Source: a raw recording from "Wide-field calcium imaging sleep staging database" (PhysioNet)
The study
A collection of widefield GCaMP calcium recordings from 12 mice, at 16.81 Hz, with each 10 s epoch scored by the authors as wake, NREM, REM or artefact. It pairs cortical imaging with sleep staging.

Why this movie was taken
It is one recording of many, from live mouse Ms12. This minute was picked to hold a change of scored state if there was one, not for what the images show. Single view of the whole dorsal cortex; the front appears to be up; outside the brain is black. Grey level reports processed GCaMP signal: mid-grey is baseline, white +3.6%, black -3.6%, one contrast throughout. Authors' scores per 10 s: awake, awake, awake, NREM, awake, NREM. No stimulus is stated. 504 frames cover 0 to 60 s, each the mean of 2 (about 0.12 s per frame), enlarged 4-fold; the file check counts only about 252 distinct frames, so some may repeat. Scale not recorded. Single cells are not resolved. The whole-brain mean appears to have been removed, so brain-wide shared changes are hidden and regions can look opposed.

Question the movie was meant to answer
How does the pattern of calcium signal across the dorsal cortex vary over this minute, and does it differ between epochs scored awake and NREM sleep?

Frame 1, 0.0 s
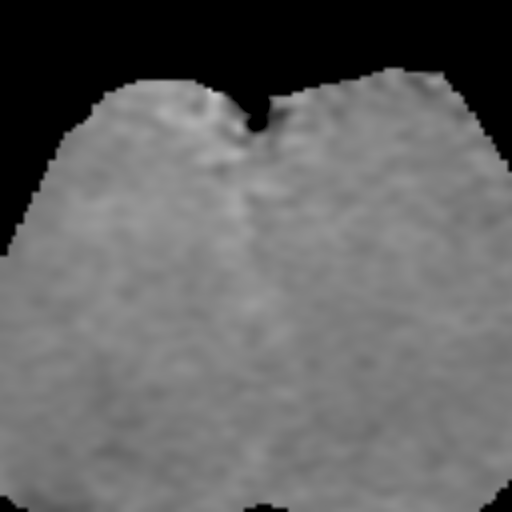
The dorsal cortex of a living mouse is seen here from above: two hemispheres meeting at the midline, with frontal and motor areas at the front, somatosensory areas at mid-level and retrosplenial and visual areas behind. When neurons fire, calcium enters through voltage-gated channels and GCaMP brightens, so each point sums the activity of many cell bodies, dendrites and axons, probably mostly excitatory neurons. Callosal fibres link matching areas, and thalamic and neuromodulatory inputs set the cortical state. In wakefulness, acetylcholine and noradrenaline are known to favour desynchronised, area-specific activity; as they fall in NREM, neurons alternate between firing and silence together, producing slow waves. The recording asks whether that shift shows across this minute.

The cortex is now in an epoch scored awake, and most areas sit near baseline, with no patch standing out in either hemisphere. Medial frontal cortex is slightly above the rest, mainly on the left, and posterior cortex slightly below. This flatness fits weakly coordinated waking activity, but removal of the brain-wide mean would also hide a shared rise or fall. The sharp light and dark edges beside the frontal midline notch are probably vessels or slight movement rather than neuronal firing.

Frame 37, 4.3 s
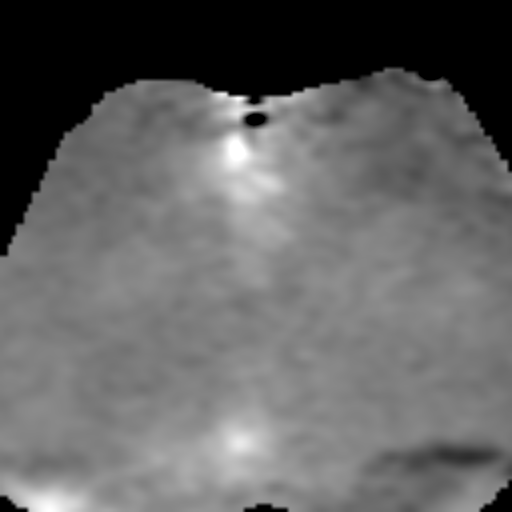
Medial cortex becomes active abruptly late in this waking epoch. Until 3.6 s the areas stay close to baseline, with only faint, brief lateral rises. Somatosensory cortex rises slightly on both sides at 3.7–3.8 s, and from 3.9 s GCaMP brightens along the frontal midline, probably over cingulate and secondary motor cortex, and in a separate patch over posterior retrosplenial cortex, both strongest at 4.3 s. The cortex between them stays much nearer baseline, so a wave sweeping along the midline is not evident. In mice, cingulate and retrosplenial areas are reciprocally connected, so a shared drive, perhaps linked to arousal or movement, could recruit both within about 0.4 s.

Movement is the likelier trigger, because the far left posterior margin brightens and a sharp streak darkens on the right just before the medial rise, a pairing already faint at 1.4 s, and such opposite margins suggest that the brain shifted. Vessels remain a serious alternative, as both patches lie near the midline sinus. The darker right frontal cortex may partly reflect mean removal rather than reduced firing.

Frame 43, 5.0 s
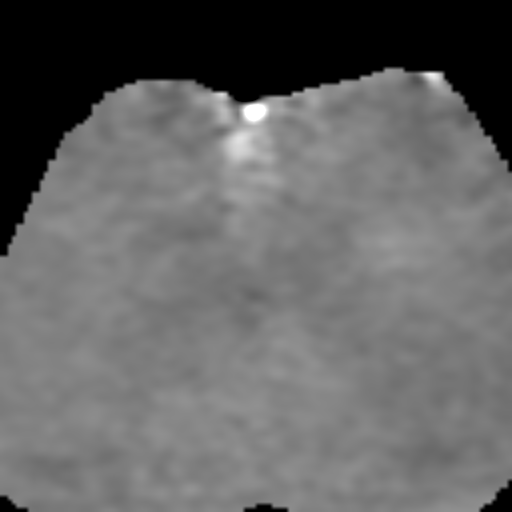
Medial cortex is returning toward baseline, and its two active areas mostly flicker together before they part. Cingulate with secondary motor cortex and the retrosplenial patch both peak at 4.3 s, both weaken at 4.4–4.5 s and both recover at 4.6–4.7 s. The retrosplenial patch is then nearly gone at 5.0 s, while cingulate and secondary motor cortex still hold a smaller, weaker signal. The shared flicker favours a common drive, and local recurrent firing could sustain the frontal area a little longer. A fall over a few tenths of a second is compatible with firing stopping and calcium being pumped out and buffered, since GCaMP decays on about that scale.

The left posterior bright margin and the right dark streak disappear between 4.7 and 5.0 s, alongside the retrosplenial fade. Brief movement or a pressure change in the venous sinuses could link all three, and a flicker about every 0.4 s could follow breathing, but two cycles cannot show that. The darker right frontal cortex also recovers, leaving the mostly flat waking pattern seen at the start.

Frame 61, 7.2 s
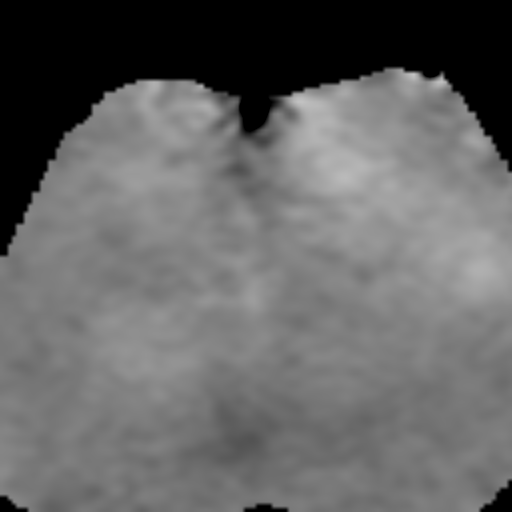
Activity shifts from medial to more lateral cortex, still within the first epoch scored awake. The remaining cingulate signal fades by about 5.7 s, while medial motor or hindlimb sensory cortex dips slightly on both sides. By 6.8 s right frontal motor cortex brightens, with a weaker rise on the left. By 7.2 s a right lateral patch, probably somatosensory, and a fainter left posterior parietal patch have joined it, while retrosplenial cortex falls below baseline. Motor and somatosensory areas are strongly interconnected, so a small movement or whisking could recruit them, though no behaviour is recorded. Opposition between somatomotor and retrosplenial cortex is known in mice, but mean removal could exaggerate it here.

A narrow midline stripe at 5.7–6.8 s probably follows the sagittal sinus. The notch swings from saturated bright to saturated dark, too extreme for neurons at this contrast, and the adjoining medial cortex darkens, so my earlier cingulate activity may have been partly vascular or movement-related.

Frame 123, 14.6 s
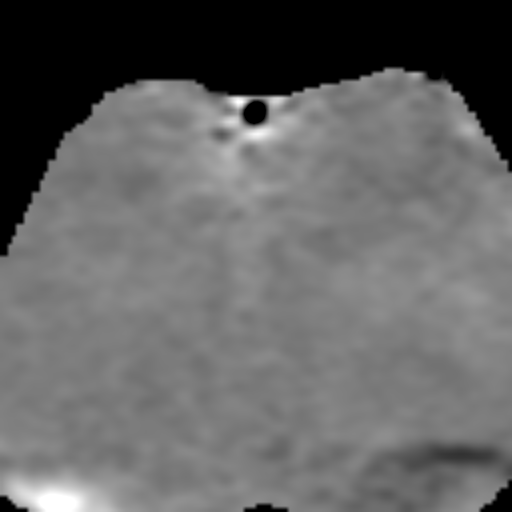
Somatomotor cortex produces two brief activations matched across the hemispheres as the mouse passes into a second epoch scored awake. Left parietal cortex is strongest at about 7.9 s, and at 8.6 s somatosensory cortex is raised by about 0.5% on both sides while retrosplenial cortex and fine vessel-like lines beside it are dark; by 9.3–9.7 s these contrasts have largely gone. Around 13.4 s frontal and motor areas sit slightly above more posterior cortex. Somatosensory cortex then rises again on both sides at 13.8–14.4 s as retrosplenial cortex falls, and both are near baseline by 14.6 s. Callosal links or shared thalamic drive, perhaps during small movements, could match the sides; two isolated events are not a slow-wave rhythm.

The posterior margins change most: the left brightens to saturation and the right darkens in a streak, growing from a faint pair at 13.4 s. Their opposite signs suggest a sideways or rotational brain movement better than equal venous filling. Retrosplenial cortex is dark under this pair, whereas it was bright under the first, so the movement does not by itself set the sign of its signal.

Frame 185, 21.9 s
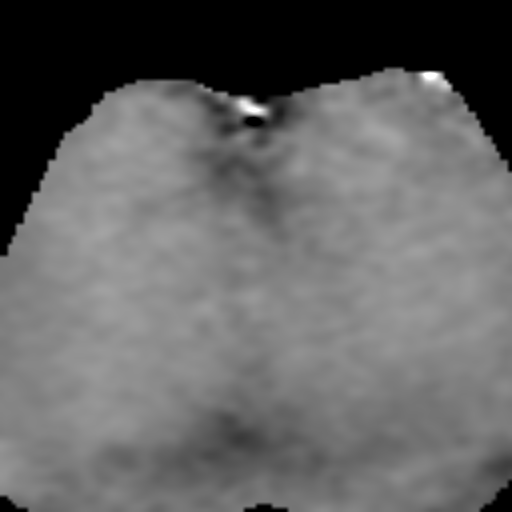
Medial cortex becomes active together at both ends in repeated surges, then reverses, all while scored awake. Cingulate and secondary motor cortex brighten with posterior retrosplenial cortex from 15.0 s, peaking near 15.4 s as strongly as before, with a midline stripe, probably the sagittal sinus, that lingers at 17.1 s. From 17.5 to 19.3 s the balance is reversed, with somatosensory cortex raised by about 0.5% on both sides and cingulate cortex low. Two more medial surges follow at about 20.0 and 20.8 s, split by a reversal near 20.4 s; medial somatomotor cortex dips with each. By 21.9 s both medial areas are below baseline and somatomotor cortex is above it.

Known mouse networks couple cingulate with retrosplenial cortex against somatomotor areas, so synchronous input followed by reduced firing could produce these swings, though mean removal would exaggerate them. Every medial surge so far falls within a bout of the posterior marginal pair, which suggests movement or arousal as the occasion. The pair is also clear at 19.0–19.3 s without a retrosplenial rise, so displacement alone does not explain the patch. The saturated frontal midline remains suspect. These waking episodes do not establish slow waves or drowsiness.

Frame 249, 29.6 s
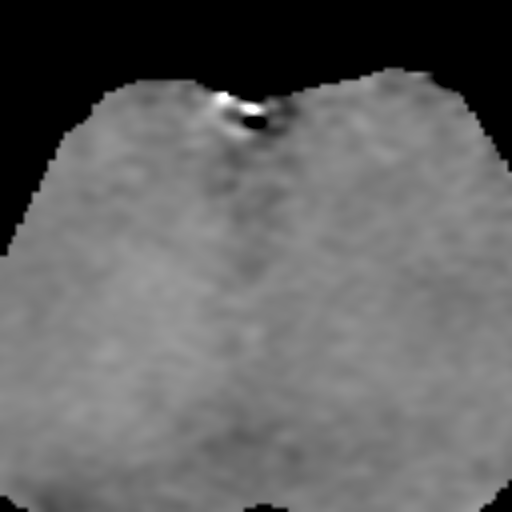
Somatosensory, parietal and visual cortex produce the largest shared event of this waking period, peaking at about 22.5 s on both sides and more strongly on the left, where parietal cortex rises by about 1%. Cingulate, secondary motor and retrosplenial cortex fall below baseline with it and stay low until about 26 s, after the posterior rise has mostly faded. Frontolateral motor cortex is active next, mainly on the right at about 25.1 s and on both sides at 27.5 s, and posterior cortex brightens briefly on both sides at about 29.2 s. Successive drive to posterior and then frontal networks, by movement or by slow swings in excitability, could produce this order. By 29.6 s most contrasts are weak, with a faint medial dip.

A slow-wave silent phase is known to last only a few tenths of a second, so one cannot explain four seconds of low medial signal. A sustained fall in input is possible, with mean removal exaggerating it. Blood volume probably contributes, because dark vessel-like lines branch from the frontal midline at 22.5 and 25.8 s. The broader retrosplenial dip is harder to explain by the sinus alone. None of this clearly marks approaching NREM.

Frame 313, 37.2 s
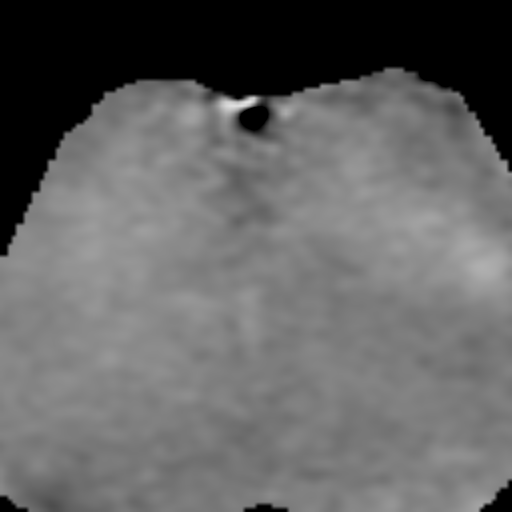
Cortex begins to alternate between front and back after the mouse enters the epoch scored NREM at 30 s. Left parietal and visual cortex flashes at about 30.8 s, just after frontolateral cortex was raised. From about 32 s frontolateral motor cortex rises and falls on both sides together, with highs near 33.3, 33.8, 34.4, 35.2, 35.8 and 36.5 s, and parietal and visual cortex tends to move the opposite way. Contrast between front and back at about 1–2 Hz averages 0.23% here against 0.08–0.14% in the three waking epochs. Under anaesthesia, delta-range calcium waves travelling from front to back leave front and back opposed once the shared signal is removed (PMC5648115), so slow waves staggered across cortex are a plausible cause; the swings are too small and irregular to prove it.

A right lateral patch, probably somatosensory, peaks at 36.0–36.1 s and returns at 36.9–37.3 s; a local slow wave or a twitch could drive it. Cingulate and secondary motor cortex still dip, most clearly near 33.4 s, whether the frontal notch is bright or dark. The medial dip itself continues from wakefulness, so it does not separate the states.

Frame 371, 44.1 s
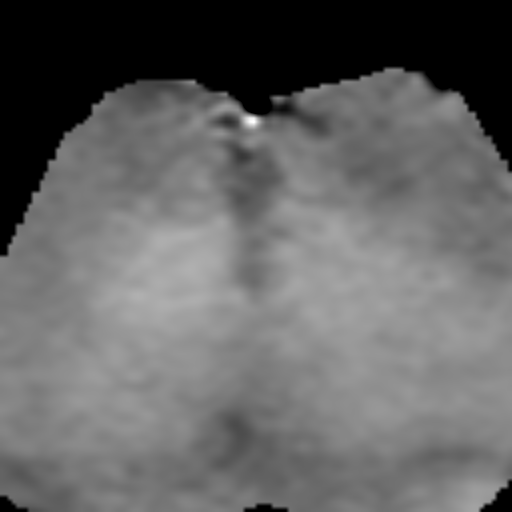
Cortex alternates front to back for the rest of NREM, then makes larger and slower swings as the mouse enters an epoch scored awake at 40 s. Somatosensory cortex is active on both sides near 37.6 s, frontolateral motor cortex is low near 38.1 and 39.5 s, with parietal and visual cortex raised, and it rises between and after these dips. Frontolateral cortex is then active at 40.2–40.4 s, mainly on the right, and posterior cortex is low by 40.8 s. Somatosensory and motor cortex produce a burst of about 0.6% in both hemispheres at 41.2–41.9 s, ending in an oblique right-sided band. Frontolateral cortex follows on both sides at 42.5–43.2 s, and medial somatosensory and parietal cortex brightens on both sides at 44.1 s, with frontolateral and retrosplenial areas low.

Callosal links or shared thalamic drive could explain this bilateral matching. The frontolateral swings now take about 2 s rather than well under 1 s, so movement on arousal or a slower fluctuation in a drowsy mouse fits better than delta waves; mean removal exaggerates the opposition. Cingulate cortex dips again, but the stripe running back along the midline at 44.1 s points to a sinus contribution.

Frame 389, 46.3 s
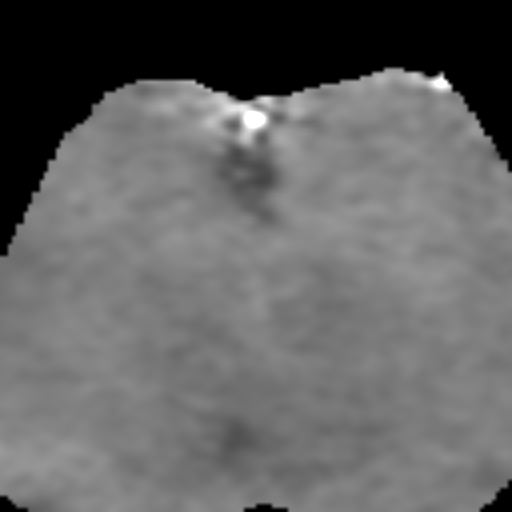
Somatosensory and parietal cortex beside the midline completes a matched burst of activity in both hemispheres, still within the epoch scored awake. GCaMP there peaks near 44.5 s, while frontolateral and retrosplenial cortex are low, then weakens at 44.9 s and is almost flat by 45.2 s. Such a brief event could reflect shared thalamic or callosal drive during a small movement, or one synchronous active phase in a drowsy mouse; the pattern alone cannot separate these.

The midline stripe and a dark line along the posterior border deepen with the burst and fade with it. Blood volume usually lags firing by about a second, so mean removal may instead darken poorly signalling sinus tissue when activity rises across cortex, modifying my vascular reading at 44.1 s. The cingulate dip outlasts the stripe, as a compact patch at 45.6–46.3 s, so the sinus alone does not explain it. A weak retrosplenial dip also returns, while lateral cortex stays near baseline.

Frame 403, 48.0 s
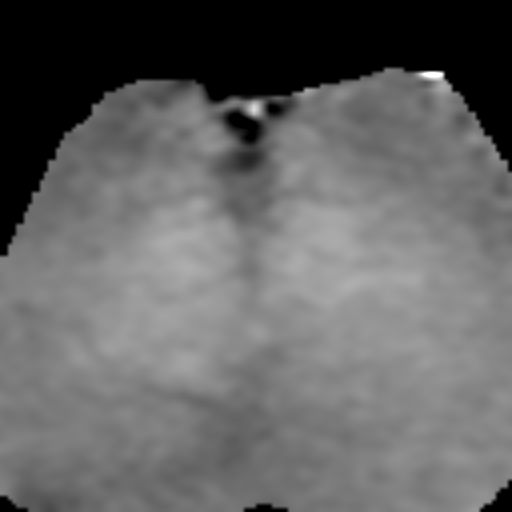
Somatosensory cortex starts another matched burst in both hemispheres, about 3 s after the last one and still in the epoch scored awake. GCaMP rises faintly in lateral cortex on both sides at 46.5 s, probably over whisker-related areas, and is clearest on the right at 47.1 s. Medial somatosensory and motor cortex has been rising since about 46.7 s and is strong on both sides by 47.1–47.4 s; at 48.0 s it remains active while the lateral patches have faded. This brief lateral lead could be activity spreading through local connections, or separate drives to whisker and then limb areas during a movement.

Retrosplenial cortex dips most at 47.1 s and frontolateral cortex is low from then on, as in the previous burst. Recurrence makes a slow fluctuation in a drowsy mouse more plausible, but repeated movement would fit too. The midline stripe appears only after the lateral onset, from about 47.4 s, so either a delayed vascular response or mean removal remains possible. The cingulate dip precedes the burst and persists through it.

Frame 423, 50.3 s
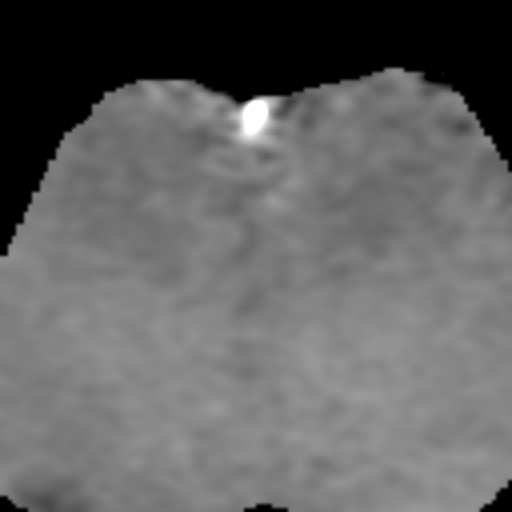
Medial somatosensory cortex on both sides ends its burst in two steps as the mouse passes from an epoch scored awake into one scored NREM at 50 s. GCaMP is still high at 48.3 s and weaker at 48.8 s. It then recovers at 49.1 s in a more compact medial parietal or limb/trunk area, strongest on the left, shrinks to two matched patches at 49.5 s, and is nearly gone by 50.3 s. This rebound is compatible with a callosally or thalamically shared slow fluctuation in a drowsy mouse, but repeated movement remains possible. The flatness just after the boundary does not mark NREM, since waking cortex looked similar at times and mean removal hides shared waves.

Cingulate cortex finally recovers between 49.5 and 50.3 s, while frontolateral cortex stays slightly low. The midline stripe remains strong at 48.8 s despite the weakened burst, so mean removal alone no longer explains it well; delayed blood-volume change in the sinus probably contributes. The notch's swing from dark to saturated bright is probably vascular or movement-related.

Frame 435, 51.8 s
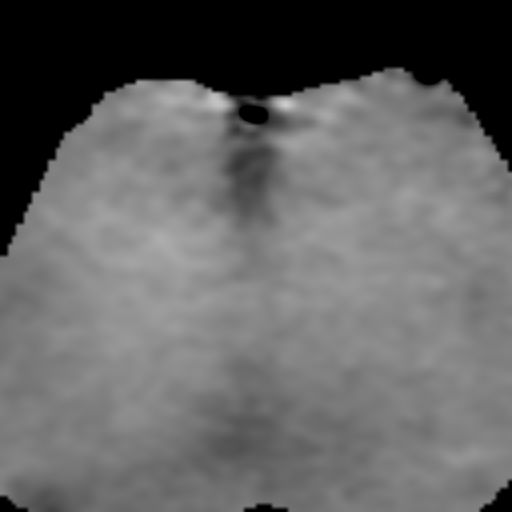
Somatosensory cortex begins another matched burst in both hemispheres, now inside the epoch scored NREM. After near-flatness at 50.6 s, GCaMP rises faintly over parietal areas on both sides at 50.8 s, then over medial somatosensory cortex by 51.1 s. It broadens and reaches forward into motor cortex by 51.8 s, where frontolateral areas have lost their dip. This back-to-front order could be an active phase spreading through local and long-range connections, or separately timed thalamic drives. Because similar but stronger bursts occurred in the preceding awake epoch, these slow bursts do not follow the score cleanly; drowsiness spanning the boundary is plausible, though small movements are not excluded.

Cingulate cortex recovered only briefly, and its dip deepens from 50.8 s while the notch flips between bright and dark. Retrosplenial cortex falls from about 51.1 s, yet the midline between them stays near baseline, so a sinus-wide blood change explains this poorly. Reduced firing is possible, with mean removal exaggerating the opposition.

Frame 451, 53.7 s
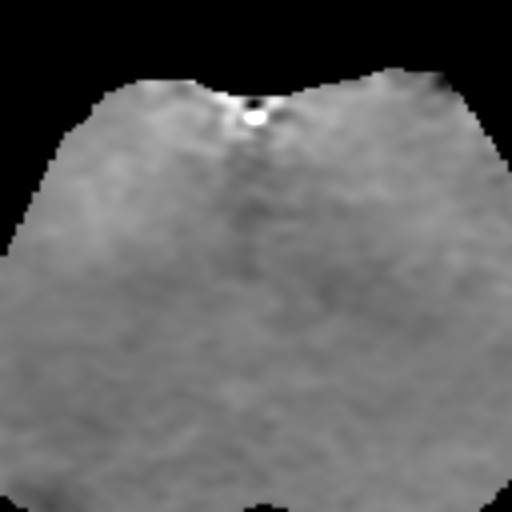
Somatosensory cortex ends its burst, and the balance then tips toward frontolateral cortex, still within the NREM epoch. GCaMP is briefly raised over right frontal motor cortex at 52.1 s, while the left somatosensory and parietal areas stay active to 52.4 s, so this burst is less evenly matched between hemispheres than the one at 44.5 s. By 52.7 s it is weak and right frontolateral cortex dips; by 53.1 s most areas are near baseline. Left frontolateral cortex rises at 53.3 s, and both sides are slightly active at 53.7 s, as medial somatosensory cortex falls below baseline, mainly on the right. That gap argues against one continuous back-to-front wave; a separate frontal drive is possible, with mean removal exaggerating the reversal.

Retrosplenial cortex recovers by about 52.7 s. The cingulate dip fades into a fainter stripe reaching back along the midline, outlasting the burst. Delayed sinus blood volume probably contributes more here than it did at 51.8 s.

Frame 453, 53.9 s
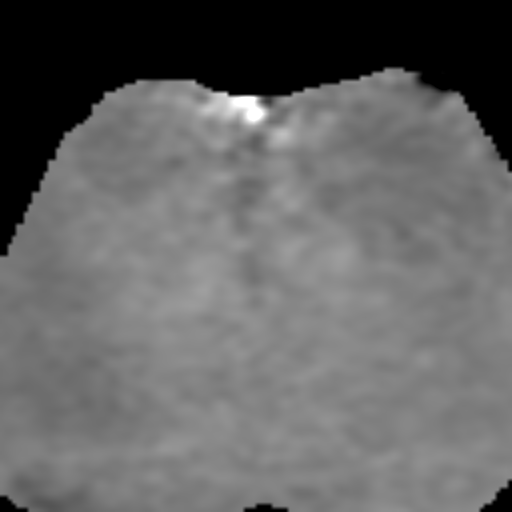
Frontolateral cortex loses its slight activity on both sides within about 0.25 s, and the balance tips back toward medial cortex, still in the NREM epoch. By 53.8 s medial somatosensory and parietal areas have recovered from their dip, and by 53.9 s somatosensory cortex sits faintly above baseline on both sides while frontolateral areas are about 0.4% below it. The contrast is far weaker than in the bursts, but its speed, bilateral match and front-to-back opposition resemble the alternation of the first NREM epoch. One swing of a delta-range wave reaching front and back at different times is therefore plausible. Mean removal would exaggerate the exchange, and a small movement could mimic it.

The notch flips from bright to dark and back within 0.25 s as the right frontal margin darkens, too fast for slow blood-volume change; pulsation or brain movement is likelier. The midline stripe persists but narrows as neighbouring cortex recovers, consistent with a sinus contribution.

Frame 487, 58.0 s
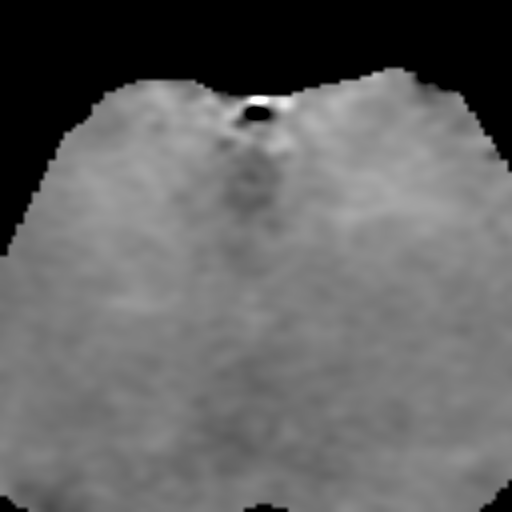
Cortex swings front to back once more and then produces another matched somatosensory burst, all within the NREM epoch. Frontolateral cortex recovers at 54.2–54.3 s and falls again by 54.6 s, about 0.65 s after its previous fall, a delta-range interval like that of the first NREM epoch. At 54.6 s GCaMP is raised over somatosensory areas on both sides, reaching farther laterally on the right, while frontolateral and retrosplenial cortex are low. The activity spreads back toward parietal and visual cortex by 55.2–55.9 s as the frontal dip widens to nearly -0.8%, then weakens at 56.7 s. Medial somatosensory cortex dips briefly at 57.3 s, mainly on the right, and frontolateral motor cortex is active by 58.0 s, with retrosplenial cortex low again.

Two timescales therefore overlap. The bursts come roughly 3–4 s apart, slower than typical mouse delta waves, and span both scores, so shared slow fluctuation in excitability is plausible and repeated movement remains possible. The quicker frontal swings fit slow waves better. Mean removal could exaggerate both. Cingulate cortex again dips as a compact patch at 57.3–58.0 s, wider than the sinus.

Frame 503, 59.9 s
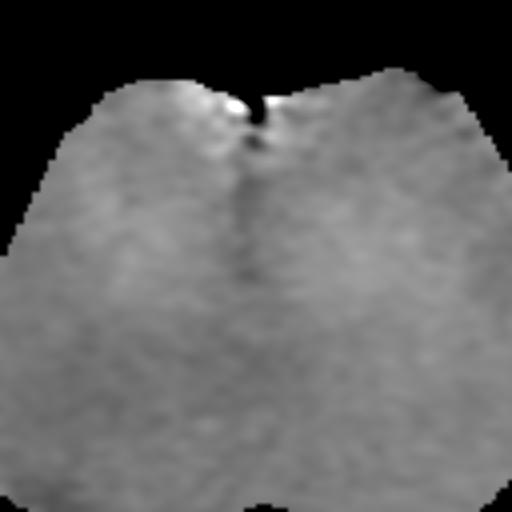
Somatosensory cortex starts another matched burst, again about 4 s after the last and still in the NREM epoch, but posterior cortex fires just before it. Frontolateral motor cortex loses its activity between 58.6 and 58.9 s. A small right lateral patch, probably whisker-related, appears at 58.9 s, and at 59.0 s posterior parietal and visual areas brighten on both sides by nearly 1% while frontolateral cortex drops. That flash is largely over about 0.1 s later, and by 59.3 s GCaMP is raised over somatosensory and adjoining motor cortex on both sides, more on the right. The burst persists, slightly weaker, at 59.9 s as frontolateral cortex recovers. The posterior lead resembles the burst that began at 50.8 s, so an active phase passing forward is plausible, though separate thalamic drives or small movements could give the same order.

The midline stripe, faint at 58.9 s, strengthens with the burst by 59.3 s, quicker than a typical blood-volume response, so mean removal probably contributes here.

Over the minute, the slow bursts occur in both scores and suggest drowsiness or movement spanning them, whereas fast front-to-back alternation is strongest in NREM.

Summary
The dorsal cortex sums the calcium entry of many firing neurons into regional GCaMP signal; callosal fibres and thalamic and arousal inputs are known to coordinate it. In the waking first half, cingulate and retrosplenial cortex surge together at 4.3, 15.4, 20.0 and 20.8 s, each time while opposite posterior margins suggest a brain shift. Somatosensory cortex is active in both hemispheres at 8.6, 14.2 and 17.5–19.3 s, and with parietal and visual cortex at 22.5 s, when medial cortex falls. In the first NREM epoch these slow contrasts shrink, and frontolateral cortex alternates with parietal and visual cortex every 0.6–0.8 s at its clearest. After the score returns to awake at 40 s, matched somatosensory bursts come near 41.5, 44.5, 47.7, 51–52, 54.6–55.9 and 59.3 s, the last three in NREM. Shared thalamic or callosal drive in a drowsy mouse could produce them; repeated small movements also could. Mean removal exaggerates opposition, and blood volume and movement probably shape the midline signal.

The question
The movie answers partly. The pattern clearly varies: nearly flat cortex at 0.0 s against matched somatosensory activity with medial dips at 44.5 s. The slow bursts and cingulate dips do not separate the states, since both occur awake (22.5 and 44.5 s) and in NREM (33.4 and 55.6 s). Fast front-to-back alternation at about 1–2 Hz differs more. Its amplitude is 0.22% in the first NREM epoch and 0.18% in the second, against 0.08–0.14% in the four waking epochs. In two other recordings of this mouse scored awake throughout, it ranged from 0.06 to 0.18%, and in three NREM epochs of another it was 0.32–0.36%. So the first NREM epoch exceeds every waking epoch checked, while the second overlaps the top of that range. Two other mice showed little or no such difference. Front-to-back opposition in the delta range is known under anaesthesia after the shared signal is removed (PMC5648115), so slow waves staggered across cortex are plausible. Mean removal hides their shared part, and one minute from one mouse cannot settle it.

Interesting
Frontolateral cortex alternates with posterior cortex faster and more strongly once NREM is scored. This could be the visible remainder of light-sleep slow waves. Confidence is moderate, because the swings are small and irregular. Restoring the mean and aligning to EEG delta waves would test it.

Posterior cortex brightens 0.3 s or less before two somatosensory bursts (50.8 and 59.0 s), whereas another begins laterally (46.5 s). Drive may enter through different thalamic or cortical routes. Confidence is low, with few bursts. Onset maps over many bursts, then silencing of candidate thalamic nuclei, would test this.

Cingulate and retrosplenial cortex surge together during apparent brain shifts, and cingulate cortex later dips as a patch wider than the sinus (45.6–46.3 s). These may be movement-linked firing and its withdrawal. Confidence is low to moderate, given nearby vessels and the unstable notch. Whisker video, EMG, reflectance imaging and a calcium-insensitive fluorophore would distinguish firing from blood or movement.

